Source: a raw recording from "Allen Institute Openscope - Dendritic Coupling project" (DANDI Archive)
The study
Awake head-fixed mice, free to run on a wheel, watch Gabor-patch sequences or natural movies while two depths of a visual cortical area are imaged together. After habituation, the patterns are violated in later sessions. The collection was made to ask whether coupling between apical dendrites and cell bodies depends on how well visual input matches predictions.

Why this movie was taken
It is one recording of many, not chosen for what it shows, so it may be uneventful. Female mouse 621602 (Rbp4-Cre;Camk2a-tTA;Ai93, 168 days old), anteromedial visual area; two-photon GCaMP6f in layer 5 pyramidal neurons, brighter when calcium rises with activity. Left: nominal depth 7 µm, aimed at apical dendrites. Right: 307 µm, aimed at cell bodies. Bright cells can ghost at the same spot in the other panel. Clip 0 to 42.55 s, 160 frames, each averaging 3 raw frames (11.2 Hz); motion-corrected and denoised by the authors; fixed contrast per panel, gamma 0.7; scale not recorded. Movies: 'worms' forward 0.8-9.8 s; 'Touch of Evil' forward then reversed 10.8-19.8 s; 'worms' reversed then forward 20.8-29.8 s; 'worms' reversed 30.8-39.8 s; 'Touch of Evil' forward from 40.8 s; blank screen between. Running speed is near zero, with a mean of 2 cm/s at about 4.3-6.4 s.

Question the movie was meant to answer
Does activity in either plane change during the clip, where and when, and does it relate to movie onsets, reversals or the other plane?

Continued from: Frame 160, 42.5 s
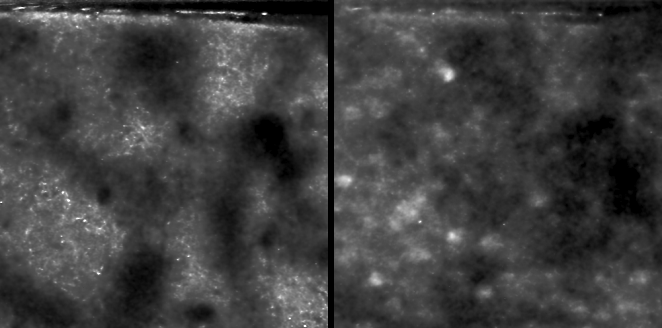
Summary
Layer 5 pyramidal neurons receive feedforward and local input mainly near the soma and feedback input at their layer 1 tufts. Calcium spikes and back-propagating spikes can couple the two ends. Here, both compartments are active throughout, but sparsely. GCaMP6f usually rises in one or a few somata within a few hundred milliseconds, then decays over half a second to several seconds, while most neighbours stay steady. Several somata recur: the edge soma at 0.0 and 40.7 s, one at 14.5 and 18.2 s, one at 20.3 and 35.6 s, one strongly at 1.6-3.2 s and weakly at 42.0 s, and a widely separated pair at 30.2 and 38.0 s. Two brief events involve the whole deep field: about ten sites at 20.3 s and more than twenty at 35.6-35.9 s, both with a neuropil rise. Tufts show brief flashes, most widespread at 11.0-11.2 s, plus one longer branch event from about 7.8 to 14.5 s. No lasting change in the population is evident by 42.5 s.

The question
The movie answers partly. Activity clearly changes in both planes. Somatic bursts follow the onsets at 0.8 and 10.8 s (seen at 1.1 and 11.0 s) but not clearly those at 20.8, 30.8 or 40.8 s, and the soma that burst at 11.0 s stays flat when the same movie returns. Activity rises after the offsets at 19.8 and 29.8 s (20.3 and 30.2 s), but many bursts, and the broadest event at 35.6 s, fall mid-movie. No population response marks the reversals, assuming they fall near 15.3 and 25.3 s; the 25.2-25.4 s tuft flash begins before the second. Averaged over this clip and three comparison clips, neither plane rises consistently at onsets or offsets. Newly active sites do coincide between planes more often than expected when one plane's record is shifted in time (about 2% of shifts do as well), with clear matches at 1.1, 7.8, 11.0, 30.2 and 38.0 s, mostly at different positions. Saturated somata leave no clear superficial ghost. The match is loose: some tuft flashes lack a burst (25.4 s) and some bursts lack a tuft event (5.1, 14.5 s). In primary visual cortex about 40% of layer 5 somatic events fade before the tuft, whereas very few tuft events lack a soma (PMC6974354). Without traced neurons or enough repeats, coupling of individual cells and prediction effects remain untested.

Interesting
1. A tuft branch is active along its visible length for several seconds, surging at 10.7 s without a comparable somatic burst. Its soma probably lies outside the field, though a local dendritic event is possible. I am confident of the event, not of its origin. Tracing the branch to its soma in a volume stack and imaging both would test this.

2. Tuft segments dim before somata that brighten with them, by 11.5 s and again by 31.3 s. Slower calcium kinetics in somata than in dendrites have been reported (PMC6974354), but longer firing, or clipping of the brightest somata in this display, would look similar. The pattern is moderately secure, the shared identity unproven. Evoking known spike trains in one identified neuron while imaging both compartments would separate these.

3. Distance does not predict which somata fire together. Two far-apart cells brighten together twice (30.2 and 38.0 s), while the abutting members of the elongated pair burst separately (1.6-3.2 s and 7.8 s). This suggests specific shared inputs rather than purely local drive. I am moderately sure of the events, but two coincidences are few. Noise correlations against distance over many repeats, with neuropil subtraction, would test it.

